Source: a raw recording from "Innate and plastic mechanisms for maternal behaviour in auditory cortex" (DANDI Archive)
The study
The authors image calcium in excitatory or inhibitory neurons of the auditory cortex of female mice while playing pure tones, recorded pup distress calls, or calls morphed to be faster or slower. They ask how much of the cortex's sensitivity to pup calls is innate, and how experience with pups and oxytocin shape it.

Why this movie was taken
It is one of many recordings made to compare responses across stages of co-housing with a mother and litter. This C57BL/6 virgin female is pup-naive, imaged before co-housing. One grey panel shows in vivo two-photon imaging of a calcium indicator (type not recorded) in inhibitory neurons; a cell brightens as calcium rises with firing. Pup calls with changed intervals between syllables were played; the session label suggests versions of call 71b, listed as prototypical. Sound times are not stored, so changes cannot be tied to a particular call. The clip is an excerpt (raw frames 772-1005 of 2020), about 0.26 s per frame, 0 to 59.14 s. Frames are a 3-frame running mean (0.8 s), lightly smoothed, with fixed contrast; brief events are blurred. There is no motion or bleaching correction. Scale not recorded; orientation may be rotated or mirrored.

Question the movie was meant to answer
Do inhibitory neurons in a pup-naive female change in brightness during a series of tempo-morphed pup calls, and if so which cells, when and for how long?

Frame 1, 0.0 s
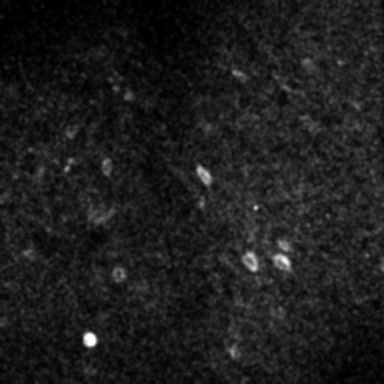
These are GABA-releasing inhibitory neurons in the auditory cortex of a living pup-naive female. Such cells are a minority of cortical neurons, which fits the sparse scatter of labelled somata here. In work elsewhere, thalamic input and neighbouring excitatory cells drive them within a few tens of milliseconds of a sound (in mouse auditory cortex, about 17 ms for parvalbumin cells and 27 ms for VIP cells after a tone; PMC4460767), and the GABA they release limits how strongly and how precisely in time the excitatory cells fire. Each spike opens voltage-gated calcium channels; calcium binds the indicator and the soma brightens, then dims over a second or so as pumps clear it. Changing the intervals between syllables asks whether this inhibition is already sensitive to call tempo before any experience with pups.

At the start, a close pair of somata with a dimmer third beside them, and an elongated soma some distance away, are moderately bright. Several show a bright rim around a darker centre, as does a fainter isolated cell, because the indicator fills cytoplasm but is excluded from the nucleus. One round cell is filled and at the display limit. It may be firing strongly, or may be an overfilled, unhealthy cell with indicator in its nucleus. One frame cannot separate activity from expression level, so this is only the reference for later changes.

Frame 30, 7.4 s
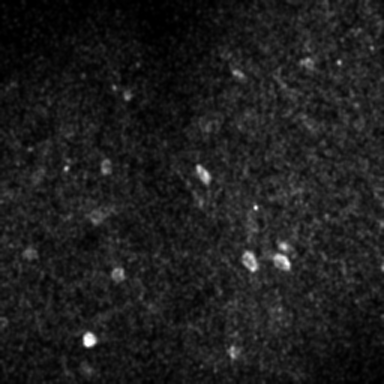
Most inhibitory neurons hold a nearly steady calcium level over these seven seconds; the close pair and the elongated cell vary by only about a tenth to a fifth, so none of them shows a large burst of firing. Their standing brightness probably reflects indicator content and resting calcium more than a response to sound.

The isolated ring-shaped cell is the exception. It nearly doubles in brightness between 3.2 and 4.1 s and falls back by 5.4 s, which a short burst could produce. The left cell of the pair, the speck above it and the surrounding neuropil also brighten near 4 s, so shared weak activity or a brief shift in depth could equally explain it.

The dim third cell beside the pair rises by up to a third near 2.0 and 3.8 s, dims at 4.9 s and recovers. Weak firing could do this, but its outline changes too, so movement remains likely.

The filled round cell is at the display limit from about 1.5 to 6 s, dips by about a quarter at 6.9 s and is recovering at 7.4 s. That dip argues against a fixed, saturated state. Isolated spikes or brief responses could be lost in the averaging and noise, so quiet here does not mean deaf to the calls.

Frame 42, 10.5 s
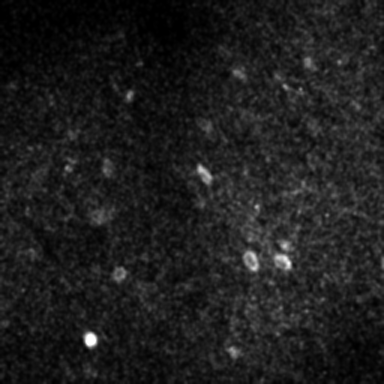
The isolated ring-shaped neuron and the filled round neuron change most in these three seconds, while the close pair stays about as bright. The ring-shaped cell brightens to about half as much again at 7.9 s and is back down by 9.0 s, keeping its position. A few spikes could lift its calcium for that long, but its dark nucleus also sharpens as the rise peaks, so a plane cutting nearer its middle could contribute.

The filled round cell is bright at 7.7 s, falls by about 40% to 9.2 s and is bright again by 10.0 s, without changing size. A fall over about a second and a half is close to the pace at which neurons clear calcium, and a fast recovery is what renewed firing would give, so a short pause in sustained firing is at least as likely as movement.

Fine structures do suggest some movement in depth. The bright speck above the pair fades, and a thin beaded process appears far from it by 10.0 s. That process is probably a neurite entering the plane; interneuron dendrites are often beaded, although calcium entry could also have lit it. Fainter background brightening around the pair could be activity in their surrounding processes, but movement could cause it too.

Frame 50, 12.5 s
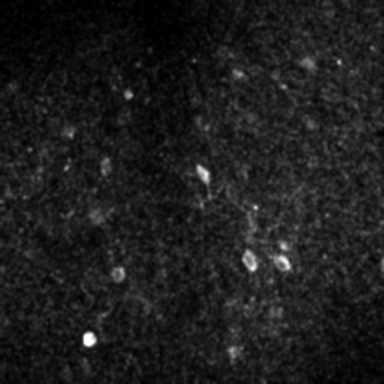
A neuron well below the close pair gives a small, fairly clear rise in calcium: it brightens by about half from 10.5 to 11.5 s and is nearly back by 12.5 s, in a place where a modest soma was already visible. A short burst of spikes, cleared over about a second, would produce this. A dim soma far to the left of the pair brightens at about the same time, and the neuropil around the pair is up by roughly a tenth at 10.8 s, so shared network activity is possible.

The dendrites come into view just afterwards, between 11.8 and 12.3 s. The elongated cell tapers into a thin process from its lower pole, and a winding neurite runs through the bright speck toward the left cell of the pair, so the speck is probably a swelling or bend on it. Another faint process appears near the filled round cell, and a dim soma-like shape below the pair. A shift in depth would reveal such thin structures, but calcium entering active dendrites would also light them. The pair's somata keep about the same brightness, which favours the shift.

The elongated soma brightens by about a fifth at 12.3 s and loses its dark centre. A small calcium rise and a different slice through it are both plausible.

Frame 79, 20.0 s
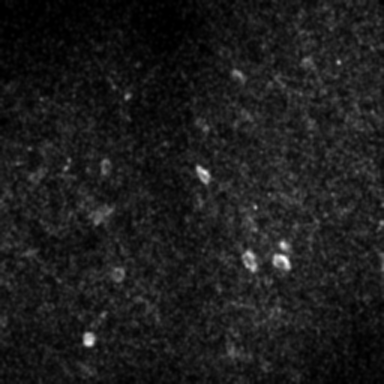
The filled round neuron gives the largest change so far, and a fall in calcium now looks the likelier cause. It drops from the display limit at 12.5 s to less than half by 17.2 s, when it is mottled, then partly recovers by 19.7 s. The soma keeps the same position and size, and the close pair stays steady, whereas a shift deep enough to halve a whole soma should alter them too; in work elsewhere, cell bodies about 10 µm across change relatively little when displaced a few microns (PMC7318612). Five seconds is slow for clearance after one burst, so firing that tapers off in steps fits better. Constant overfilling alone looks insufficient, though clipping hides what came before.

The dendrites seen at 12.5 s have largely vanished by 13.8 s, and the elongated soma, now without its lower process, regains a dark centre by 20.0 s. This supports a passing depth shift for the fine processes. A branching neurite likewise appears far above the pair at 18.7 s and fades, and the dim soma far to the pair's left stands out at 18.4 s.

The small third cell brightens after 13.8 s, by about a third at 17.8 and 19.2 s. Weak firing is possible, but its neighbour's outline changes too.

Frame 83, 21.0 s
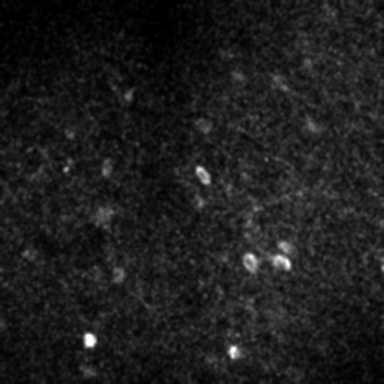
A neuron well below the close pair gives the clearest candidate yet for a calcium rise. Only a faint patch marks this cell at 20.0 s; it brightens by 20.5 s and is more than two and a half times brighter, with its centre at the display limit, by 21.0 s. A burst of spikes could raise calcium this fast, and the averaging may stretch a sharper onset. The soma has been visible in this same place before, at modest brightness, so a new cell need not have entered the plane.

The filled round cell climbs back toward the display limit over the same second, keeping its outline. A shared excitatory drive to both neurons would explain the timing, although chance or a common movement could too.

Some smaller changes do suggest movement: the small third cell becomes dimmer and broader, the elongated soma shows a more complete rim with a faint patch near its lower pole, and the bright speck above the pair fades. The close pair itself keeps about the same brightness. Such a shift may reshape thin structures but would hardly make one soma flare and leave its neighbours alone. A slow decay in the lower cell would favour firing.

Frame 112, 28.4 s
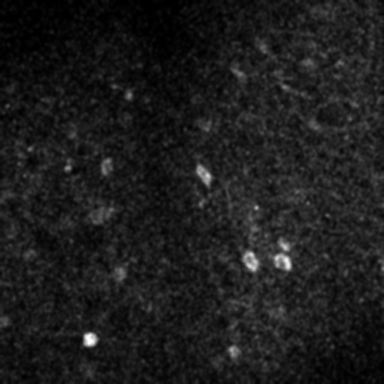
The neuron below the close pair completes a two-peaked calcium transient, probably from two bursts of spikes. It dips by nearly a third at 21.8 s, climbs to a second, slightly higher peak at 22.3-22.5 s, then decays with a time constant of about one second and is a faint patch by 24.6 s, so the event lasts roughly four seconds from its onset near 20.5 s. Pumps and exchangers clearing calcium, together with slow unbinding from the indicator, give such a decline. The close pair keeps similar brightness, and by 28.4 s the cell is again a recognisable but modest soma in the same place, although movement may still contribute. Whether a call drove the firing is unknown.

The filled round cell partly matches this event. It stays at the display limit around 21.5-22.8 s and falls by about a third by 24.1 s as the lower cell fades, which would fit a shared drive. It then recovers alone by 25.3 s and dips again near 26.4 s, so the two are not simply locked together.

The isolated ring-shaped cell brightens near 22.5 and 25.1 s, at the second peak with a sharp dark nucleus; weak firing or a better-centred slice could do this. A thin curved neurite emerges below the elongated cell by 28.4 s, probably as the depth shifts.

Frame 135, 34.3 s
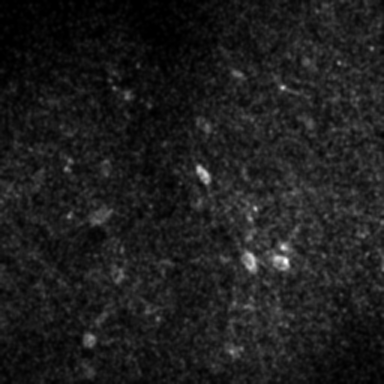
The filled round neuron loses brightness over about five seconds, and a real fall in calcium is the likeliest cause. It is still at the display limit at 29.4 s, drops by 30.2 s, holds until about 31.5 s, then dims to a mottled soma at about a third of its starting brightness by 34.3 s. The soma keeps its size throughout, and until 33.3 s the close pair and the nearest ring-shaped cell largely keep their outlines. The slow, uneven decline would fit sustained firing that tapers off, with calcium cleared between weaker bursts, but clipping hides any onset, and a fixed overfilled state explains it poorly.

Movement may contribute at the end: by 34.3 s the ring-shaped cell has broken up, short neurites appear near the round cell, and the third cell beside the pair has shrunk to a bright spot. The elongated soma looks brighter and more filled from 32.3 s, by about a quarter, possibly from weak firing. The neuron below the pair shows no second transient.

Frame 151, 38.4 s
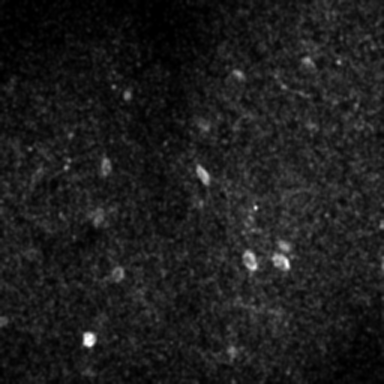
The filled round neuron climbs back to the display limit over about four seconds, most likely because firing resumes in steps and refills its calcium. It brightens by 35.6 s, holds at 36.4 s, then is strong from 37.1 s, roughly two and a half times brighter at 38.4 s than at 34.3 s. Its size does not change, and the close pair stays about as bright, so a change in the slice alone would have to affect this soma far more than its neighbours.

A smaller return in depth probably accompanies it. The nearest ring-shaped cell regains its cytoplasmic rim and dark nucleus, the short neurites near the round cell disappear, and the third cell beside the pair changes from a bright spot to a broader, dimmer oval. The neuropil around the pair is also about a tenth brighter near 36 s, which could be shared activity.

The close pair mainly shows clearer nuclei, and the elongated soma dims slightly as its rim sharpens, which weakens the case for its weak firing. The neuron below the pair remains faint, so its earlier transient has not recurred.

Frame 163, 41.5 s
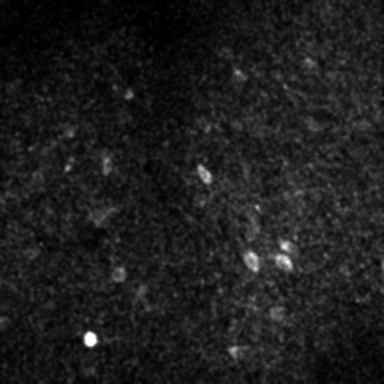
The filled round neuron stays at or close to the display limit from about 38.9 to 41.5 s, so its calcium may be staying high through sustained firing, but clipping hides most of any rise or decay.

The left cell of the close pair brightens by about a fifth at 39.2 s, its brightest in the movie so far, and is back by 40.2 s. A dim soma below the pair brightens by half over the same second and the neuropil rises slightly. Weak shared activity would do this, but so would a brief shift in depth, and the rise is small.

The third cell beside the pair is briefly a compact brighter spot at about 39.2 s, is back to its earlier level by 39.9 s as it broadens, and then climbs by about a third to 41.5 s. Weak firing is possible, but the pair's nuclei blur around 40.5-41.0 s and the long neurite far above them breaks up, which suggests that the brain is moving in depth again. The neuron well below the pair gains a short side process by 41.0 s, probably a dendrite entering the plane, while its soma brightens only modestly, unlike its earlier transient.

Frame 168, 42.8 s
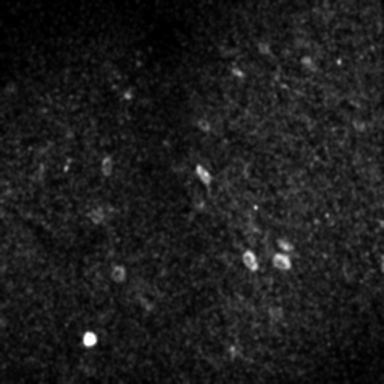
The inhibitory neurons show no clear new calcium transient; the imaging plane most likely moves through them again, mainly between 42.0 and 42.5 s. The close pair keeps much the same brightness while both dark nuclei sharpen and the right-hand cell broadens, and the isolated ring-shaped cell and an oval cell farther above it also gain clearer rims. That is what slicing nearer the middle of these somata would produce.

Other structures change over the same second. The third cell beside the pair goes from a compact bright spot to a dimmer oval, which weakens the case for its weak firing after 39.9 s. The neuron well below the pair loses its side process and shrinks to a faint spot, so its earlier modest brightening was probably movement too. A thin process reappears at the elongated cell's lower pole, without a clear rise in its soma.

The filled round neuron stays at the display limit, so sustained firing there can be neither shown nor excluded.

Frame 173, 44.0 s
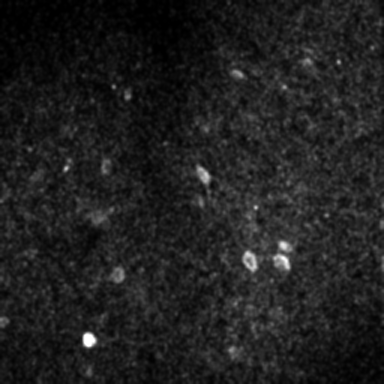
The third cell beside the pair gives the best candidate for activity here: it is weakest at about 43.3 s, then brightens by nearly half by 44.0 s and becomes more compact. A few spikes could raise calcium this fast. The isolated ring-shaped cell brightens by about a third over the same second, the neuropil around and below the pair rises by about a tenth, and the left cell of the pair by about a tenth, so a shared excitatory drive is possible.

The same second also brings signs of a shift in depth. The elongated cell's lower process is lost by 43.0 s and is back by 43.8-44.0 s, while its soma keeps similar brightness, so the dendrite is probably leaving and re-entering the plane. The third cell's larger neighbour changes from a filled oval to a crescent, and the left cell of the pair opens into a clearer ring around its nucleus. Movement therefore probably contributes, and the two causes cannot be separated yet.

The filled round neuron dips slightly below the display limit at 43.5 s and is back near it by 44.0 s, so it is not held at a fixed ceiling.

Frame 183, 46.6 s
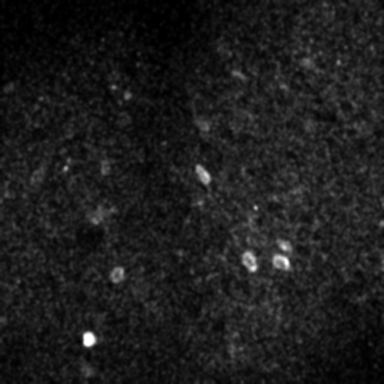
The small third cell beside the close pair completes a rise and fall that could well be a calcium transient from a few spikes. From its weak point near 43.3 s it peaks about 70% brighter at 44.5 s, its largest change in the movie so far, then dims to a faint oval by 46.6 s. A fast rise and a decline over about two seconds fit calcium entering in a burst, then being cleared while the indicator unbinds.

The isolated ring-shaped neuron also brightens, more slowly, to about 60% above its level at 43.0 s by 45.3 s, and is still bright at 46.6 s with a clear dark nucleus. Together with the neuropil rise near 44 s, this may be a shared bout of weak activity.

Movement is not excluded. The third cell made a smaller change from compact spot to dim oval when the plane shifted near 42 s, its larger neighbour goes from crescent to a more complete ring, and the left cell of the pair gains a bright spot at its lower end. The neuropil below the pair and the faint neuron there dim by 46.6 s. The filled round neuron stays clipped.

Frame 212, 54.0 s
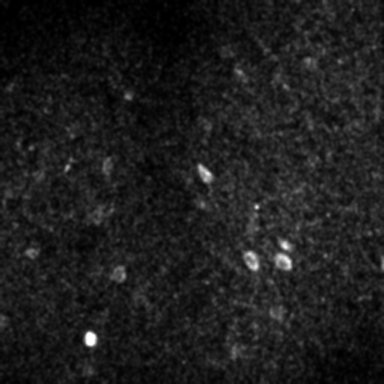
The small third cell beside the close pair brightens three more times, which keeps weak repeated firing possible. It peaks at 49.4 s, about 30% above its level at 46.8 s, falls to a low point at 50.7 s, rises slightly at 51.7 s and is bright again at 54.0 s. Earlier peaks came near 41.5 and 44.5 s, so the intervals range from about two to five seconds. That irregularity gives no support for a fixed rhythm, and without sound times no peak can be tied to a call.

At 49.2 s the left cell's nucleus blurs, as in a depth shift; at 54.0 s both nuclei of the pair stay visible, making firing more plausible. Even so, a dim soma below the pair and another far to their left appear by 54.0 s, so the plane has probably moved. The isolated ring-shaped cell stays raised until about 47 s and then fades to its usual level.

The neuron well below the pair brightens only modestly around 49.2-50.2 s. The filled round neuron falls by about a third at 52.7 s and recovers by 53.5 s; a short pause in sustained firing is the likelier cause, because the soma keeps its outline.

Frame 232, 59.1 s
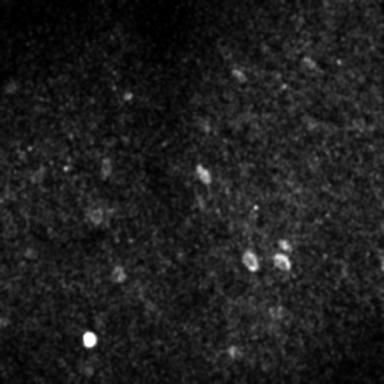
The filled round neuron falls from the display limit after 54.8 s, is mottled by 55.8 s, holds there for about a second, reaches its lowest point, about half, at 57.9 s, and is back at the limit by 59.1 s. A pause or tapering of sustained firing, followed by a fresh burst, fits this slow fall and fast rise, and the soma keeps its size. Some movement accompanies it: the isolated ring-shaped cell and the left cell of the pair lose their dark nuclei around 55.8-56.6 s and partly regain them, while the dim soma far to the pair's left fades.

The small third cell is dim from 54.8 s, lowest near 56 s, and brightens again at 58.4-58.9 s together with the round cell, the ring-shaped cell and the neuron below the pair. A shared drive or a return in depth could lift all of them. The third and round cells changed oppositely near 34-38 s, so neither cause explains every change.

The strongest transient in the clip remains the two-peaked one in the neuron below the pair, from 20.5 to about 24.6 s. The round cell's falls and recoveries are probably calcium changes as well, and the third cell's rise near 44.5 s is a weaker candidate. None can be assigned to a call or tempo.

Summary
Auditory cortical inhibitory neurons release GABA, which limits the strength and timing of excitatory firing. Their spikes admit calcium, so the indicator brightens in the soma and dims as calcium is cleared. In this pup-naive female, the close pair and the elongated cell kept nearly steady brightness, varying by about 5%. The neuron well below the pair gave the best transient: after a small rise at 11.5 s it rose from about 20.5 s, peaked at 21.0 and 22.4 s and decayed with a time constant of about one second, probably from two bursts of spikes. The filled round neuron fell to half or less near 17, 34 and 58 s and recovered each time, with shorter dips near 7, 9, 24, 26 and 53 s. Its soma kept its size, the pair did not change with it, and a nearby neurite came and went independently, so calcium changes probably explain most of this. The third cell beside the pair brightened by about 70% at 44.5 s and more weakly at other times.

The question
The movie answers this partly. Some inhibitory neurons do change brightness during the series. The clearest is the neuron below the pair, for roughly four seconds (faint at 20.0 s, peaks at 21.0 and 22.4 s, faint at 24.6 s). The round neuron's slow falls (12.5-17.2, 29.4-34.3 and 54.8-57.9 s) are probably also changes in firing, although clipping hides its peaks. The third cell's rise (43.3-46.6 s) and the isolated ring-shaped cell's brief rises (such as 4.1, 7.9, 25.1 and 45.3 s) are weaker candidates, because outlines change in the same periods. Without sound times, no change can be called a response to a call or tempo. Steady cells are not shown to be unresponsive, since averaging could hide brief firing.

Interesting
1. One neuron showed a strong transient while the pair stayed steady, and the round neuron rose and fell with it between 20 and 24 s. Sparse recruitment of a few cells by a shared input could explain this; responses in auditory cortex are known to be sparse and to differ between neighbours (PMC5830453). I am fairly sure of the transient and unsure of its cause. Repeated calls with logged onsets, a movement reference label and later subtype staining would test it.

2. The third cell's brightenings after 39 s come at irregular intervals of about two to five seconds, so they do not show a rhythm. They may be weak firing, movement, or both. My confidence in firing is low except for the larger rise at 44.5 s. Its unaveraged trace could be compared with sound times, silent periods, breathing and a structural channel.

3. The round neuron looks filled, without a dark nucleus, yet varies about threefold. In other work, neurons with indicator in the nucleus are less responsive (PMC9699699), so a fixed overfilled state was a fair first guess. However, in a later recording of the same field in this mouse, what appears to be the same cell rests at about a fifth of its peak and shows distinct transients that decay in about a second. I therefore favour persistent firing with pauses here, with moderate confidence; movement may add to it. Lower gain, volumetric imaging and targeted electrical recording would test this.

